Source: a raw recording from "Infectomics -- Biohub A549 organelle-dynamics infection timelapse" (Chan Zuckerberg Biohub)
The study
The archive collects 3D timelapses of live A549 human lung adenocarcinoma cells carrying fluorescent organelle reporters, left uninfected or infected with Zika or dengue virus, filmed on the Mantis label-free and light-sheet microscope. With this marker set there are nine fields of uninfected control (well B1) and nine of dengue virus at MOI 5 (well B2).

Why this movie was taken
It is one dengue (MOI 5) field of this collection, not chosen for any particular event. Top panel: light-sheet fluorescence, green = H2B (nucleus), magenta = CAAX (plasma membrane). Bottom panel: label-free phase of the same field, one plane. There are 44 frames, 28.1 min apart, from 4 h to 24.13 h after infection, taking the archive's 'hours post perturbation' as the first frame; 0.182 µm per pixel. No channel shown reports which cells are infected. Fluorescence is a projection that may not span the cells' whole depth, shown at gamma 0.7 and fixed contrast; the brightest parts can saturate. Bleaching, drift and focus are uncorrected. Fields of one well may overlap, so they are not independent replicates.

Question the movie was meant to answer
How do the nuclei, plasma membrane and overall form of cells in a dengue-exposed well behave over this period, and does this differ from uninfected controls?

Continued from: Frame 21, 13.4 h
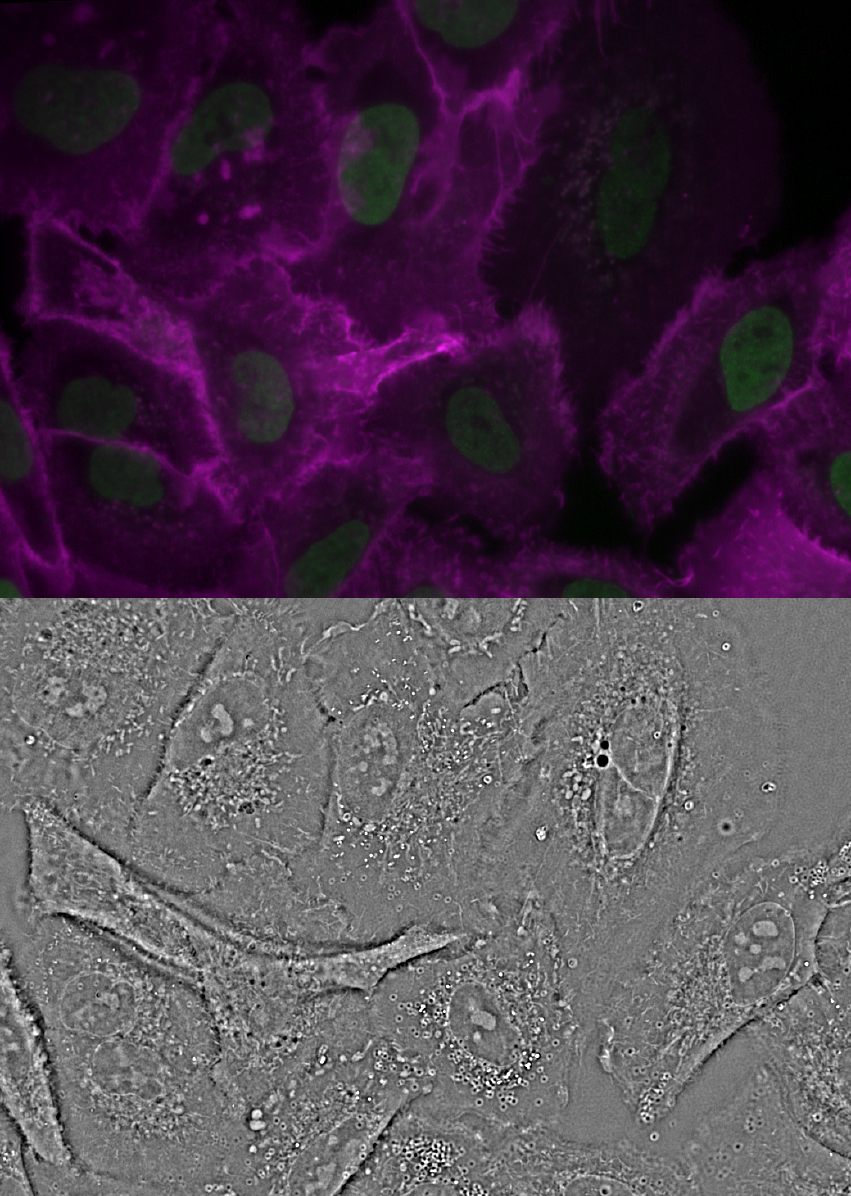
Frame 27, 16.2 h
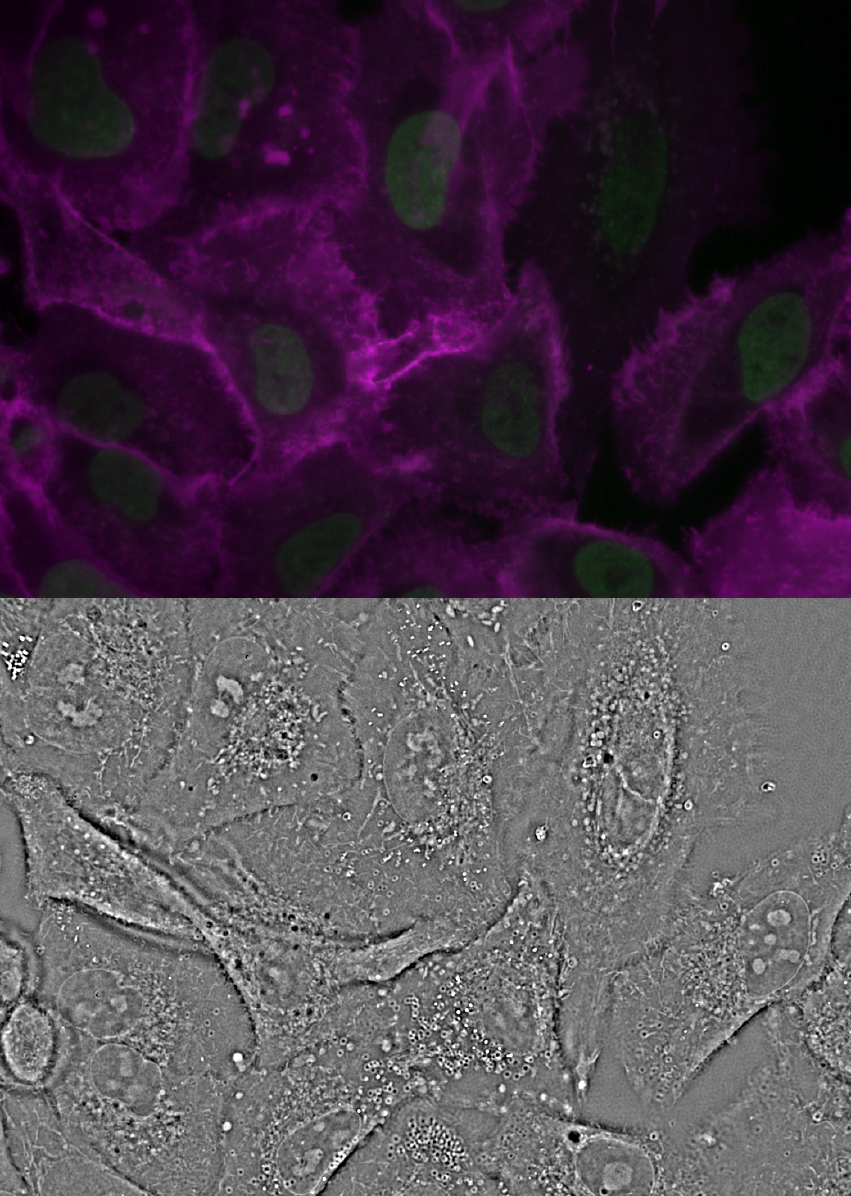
The slim edge cell that was beaded at the start now divides, the first mitosis in the patch. It stays elongated with an interphase nucleus until 15.2 h, rounds up by 15.7 h with H2B condensed into bright, irregular clumps, and by 16.2 h two smooth round bodies touch where it lay, each with its own compact H2B mass. Chromosome condensation, segregation and cytokinesis thus fit within an hour, as expected of a healthy mitosis. The field edge cuts the upper daughter and no metaphase plate is caught. Its division shows that the early blebbing did not stop this cell from cycling.

The flat cell under the spindle, whose nucleus had been bean-shaped, spreads a fringed lamella by roughly 10 µm toward its upper neighbours. Its nucleus follows only about 6 µm, partly with the common shift, so its front extends further than its body is carried.

The central cell's diffuse CAAX patch switches sides of its nucleus around 15 h; this weakens the earlier idea of a persistent endosomal accumulation and favours passing folds or mobile membrane. The left-hand neighbour's bodies regroup into fewer clusters. In the cell below the cleft, granules disperse from around the nucleus to one side. None of this identifies dengue.

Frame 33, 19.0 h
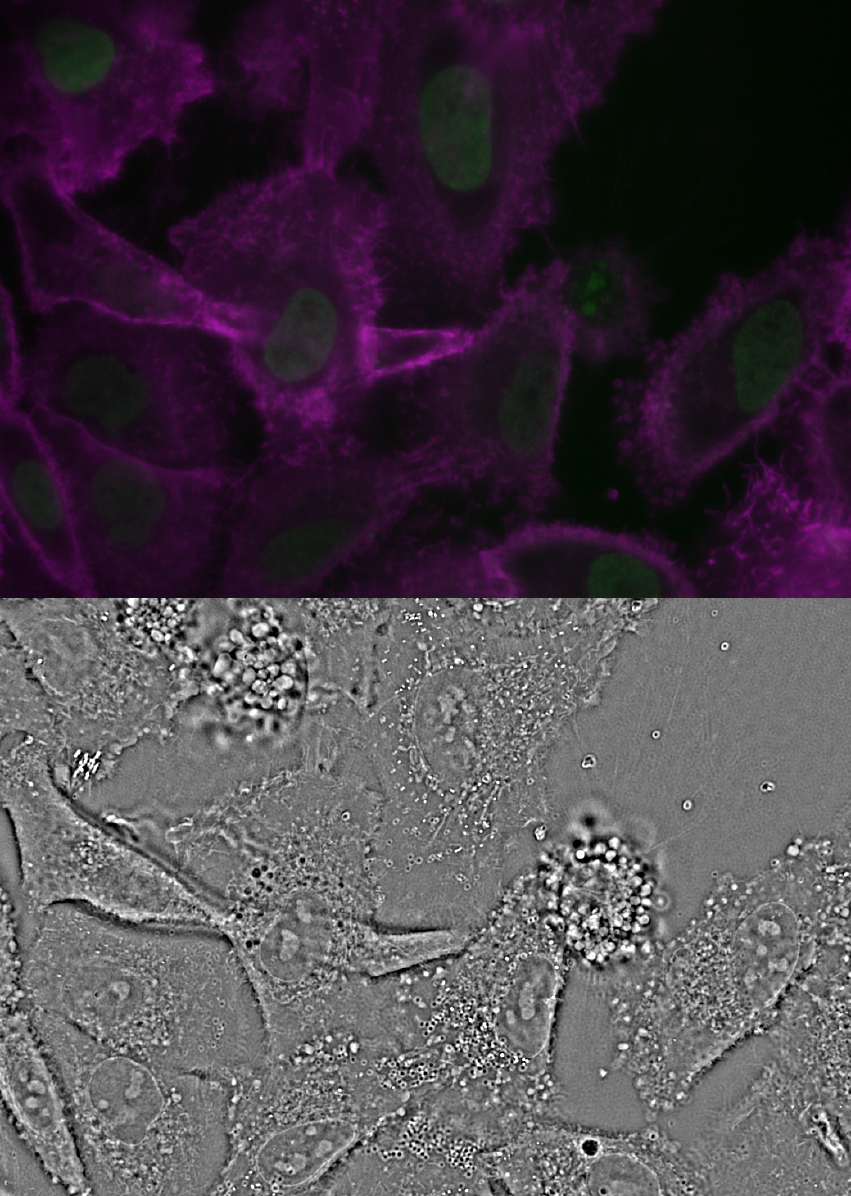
Death now strikes the patch abruptly, probably by apoptosis. The binucleate cell is still flat at 18.0 h; by 18.5 h it has torn off its substrate into a blebbing ball, leaving fine strands behind, and by 19.0 h its H2B is broken into bright specks. The upper-left cell goes in the same step, its nucleus reduced to faint H2B specks inside a blebbing mass, and its neighbour beside the central cell, with CAAX-positive bodies and an intact nucleus at 18.5 h, follows by 19.0 h. The upper pair were in contact, but the binucleate cell lay some 75–100 µm away with the surviving central cell between. Caspase activation probably drives actomyosin blebbing and chromatin fragmentation. No clear collapse precedes the detachment.

Bordering cells stay attached with intact nuclei, and one with a bright nucleus advances from above into the upper-left cell's place by 19.0 h. Dengue is known to kill A549 cells by apoptosis, although in one study this became prominent only by 48 h (PMC3817122). Three uninfected fields filmed the same way show no such collapse over these hours, which makes imaging stress alone less likely.

The two rounded bodies seen at 16.2 h respread by about 17 h, and at least one slim daughter with a decondensed nucleus and nucleoli results, confirming division there.

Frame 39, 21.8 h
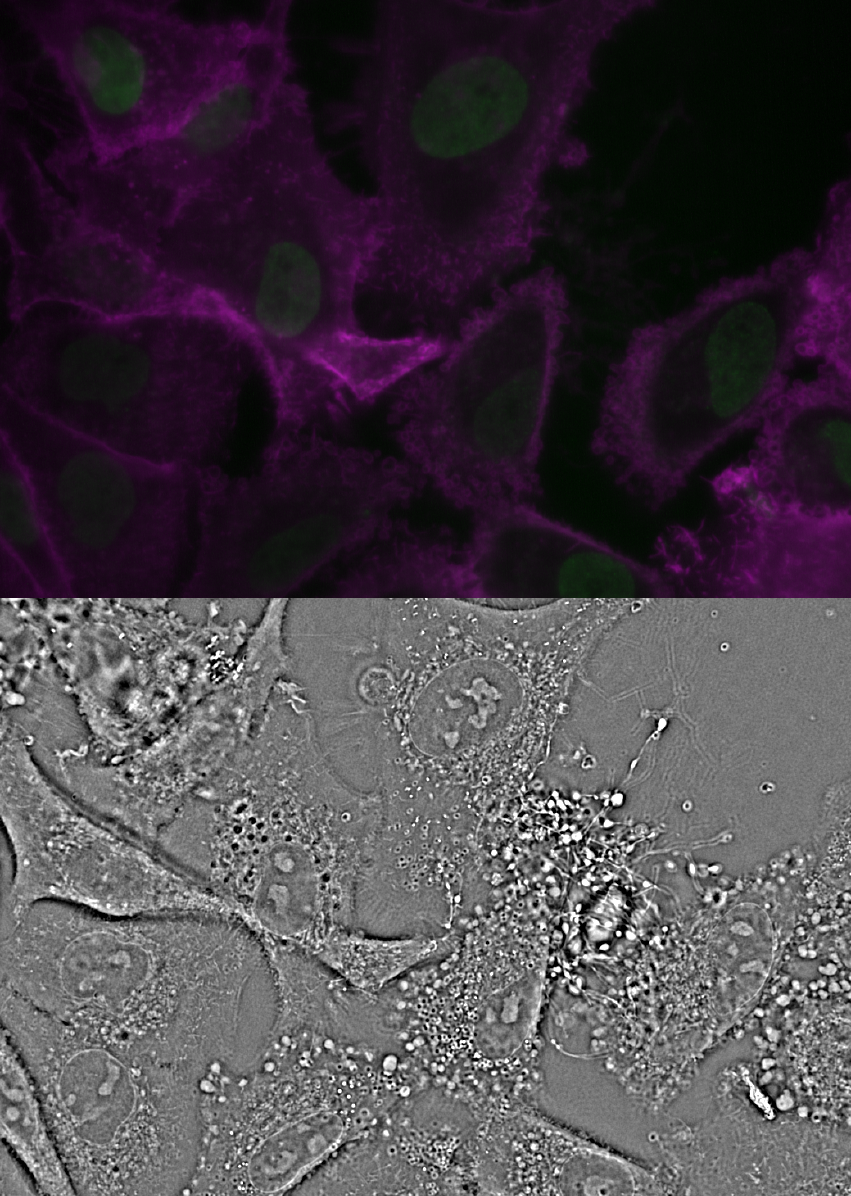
The dead binucleate cell is now disassembling. Its blebbing ball holds until 19.9 h as the fragmented H2B fades, bursts into scattered bodies at 20.4 h, and by about 21 h trails beaded strands across the substrate. These resemble the beaded apoptopodia of dying monocytes, but those were not found in two epithelial lines (PMC4490561), so some may be old retraction fibres carrying debris. The fluorescence loss suggests leakage or degradation, with lifting out of the imaged depth also possible. The upper dead material breaks up and spreads too.

Survivors meanwhile partly seal the upper-left gap. A nucleus entering at the top travels roughly 20 µm toward the bright-nucleus cell that has taken the dead upper-left cell's place, and the flat cell below advances its lamella, with its nucleus moving about 9 µm, to meet them, probably by actin-driven crawling into freed space. That cell's dark droplets multiply and enlarge, from a few to about ten large ones by 20 h, consistent with lipid droplets or vacuoles. Bright spheres accumulate over lower and right-hand cells, perhaps surface blebs or deposited debris. No further cell clearly dies, so the earlier burst has not spread; infection still cannot be assigned.

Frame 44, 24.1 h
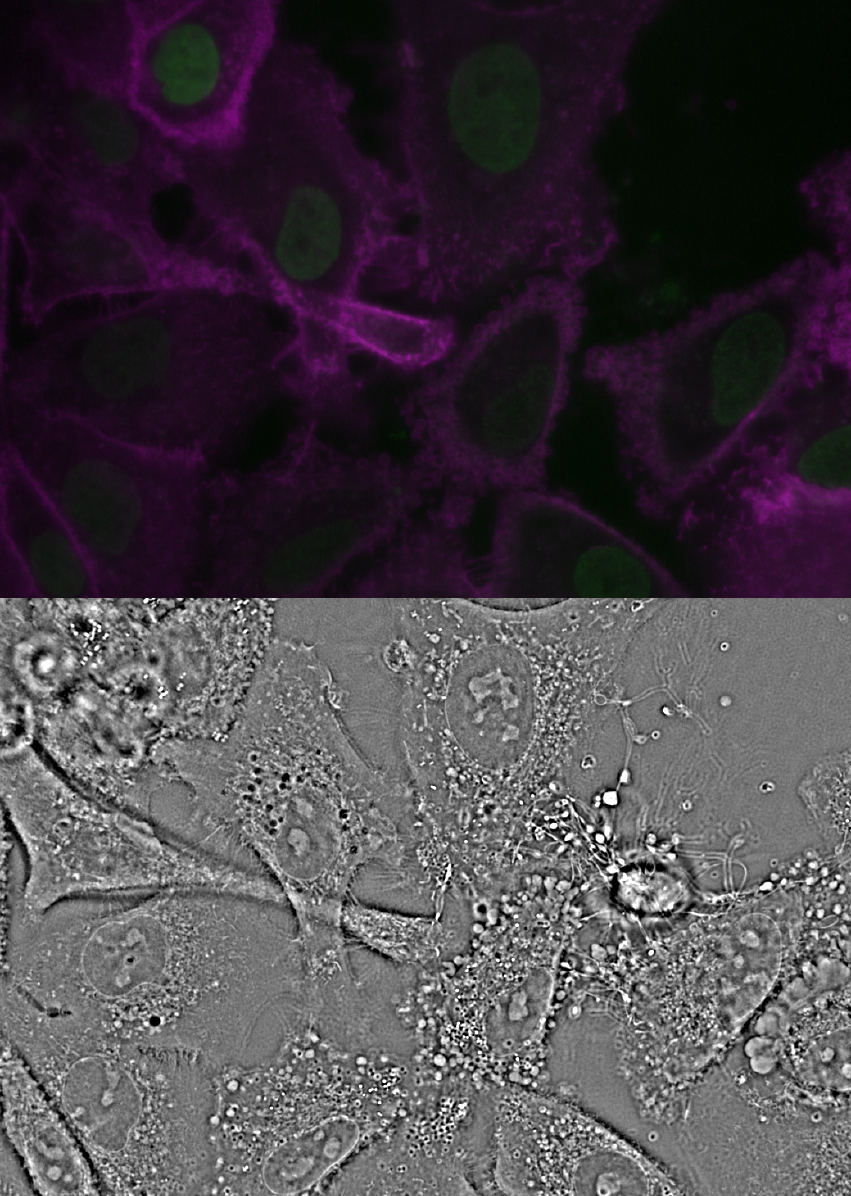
The surviving cells remain motile after the deaths, and the droplet-laden cell now migrates as a whole. Its nucleus moves about 10 µm toward the top, its droplets sit mostly at the nucleus's leading side, and a ruffled lamella spreads ahead. Behind it the rear thins to fibres and the gap there widens, consistent with actin-driven advance and actomyosin retraction; its droplets have not stopped it crawling.

At the upper left, two nuclei slide past each other in opposite directions, each by more than 10 µm, so the cells probably overlap. The brighter one gathers into a compact, CAAX-rich cell, and a small hole opens below, so the earlier seal was incomplete. The long spindle cell's triangular arm narrows to a blunt process from about 23.7 h.

The loose dead material thins, leaving a tethered refractile clump; detachment or uptake by neighbours could explain this. Large rounded lobes grow along a right-hand border from about 22.3 h. CAAX outlines them as rings, which favours membrane blebs on the living cell over deposited debris, and its nucleus stays intact. No further cell clearly dies; linking any of this to dengue needs a marker of infection.

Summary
This A549 patch behaves as a loosely coupled epithelium: adhesion and actomyosin probably set how cells spread, pull apart and refill gaps. From 4.0 to about 7.7 h, the binucleate and central cells polarise and crawl forward, spreading lamellae and leaving retraction fibres, while the central cell's nucleus makes nearly half a turn. By 10.6 h the binucleate cell has settled under a broad, thin lamella, and the beaded edge cell has recovered as a slim spindle. In a flat cell lying partly under a long spindle cell, the nucleus becomes bean-shaped and rounds again from about 12 h.

The once-beaded cell condenses its chromatin at 15.7 h, splits into two by 16.2 h and gives at least one respread daughter by 17 h. At 18.5–19.0 h three cells detach: two touching neighbours at the upper left and the binucleate cell, which blebs and fragments its chromatin, probably by apoptosis. By about 21 h its remains include beaded strands. Survivors crawl into freed space, partly sealing the upper-left gap, and stay motile to 24.1 h. H2B and CAAX signals also fade steadily in uninfected fields, so much of the loss is probably bleaching.

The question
The movie answers the first half partly. Most nuclei stay intact and in interphase, plasma membranes keep protruding and retracting, and cells other than the dividing one remain flat through 16.2 h (5.4, 10.6 and 16.2 h). The late change is rounding, blebbing and loss of three cells (18.5–19.0 h), with H2B fragments seen in two, and rounded blebs over some survivors (24.1 h). For the comparison, three uninfected fields show no such blebbing detachment over the same hours, only rounding around mitosis and some rounded but intact cells. Two other dengue-well fields show it repeatedly, from about 13 h in one; the other already holds a dead cell at 4.5 h and loses more from about 17.6 h. Small bright surface spheres also appear in an uninfected field, so they are not specific. This supports more death in the dengue well, but it compares one well with one well, no marker shows infection, and dim late fluorescence limits judgement of chromatin and vesicles.

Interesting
1. Three cells die within about an hour, with no clear earlier collapse, although one lies 75–100 µm from the others with a survivor between. A shared trigger, such as similar infection timing or a diffusible signal, is possible; chance is not excluded. I am confident of the deaths, less so of a link. Caspase and viral-antigen reporters and spatial statistics across B1 and B2 would test it. In one A549 study dengue-induced death became prominent only by 48 h (PMC3817122), so these would be early deaths.

2. The droplet-laden cell crawls and survives while its large dark droplets rise from a few to ten or more. They may be lipid droplets or vacuoles, from stress, uptake of dead material or altered lipid metabolism. The increase is clear and starts before its neighbours die, the identity uncertain. BODIPY and lysosomal dyes, with NS3 staining afterward, would separate these.

3. One nucleus dents and rounds again within hours, suggesting passing pressure from the cytoskeleton, organelles or the overlying spindle cell rather than a fixed viral compartment. I am moderately sure of the reversal, since this is a projection, and unsure of its cause. Volumetric imaging with tubulin, ER and lamin markers, plus nocodazole, would test it.

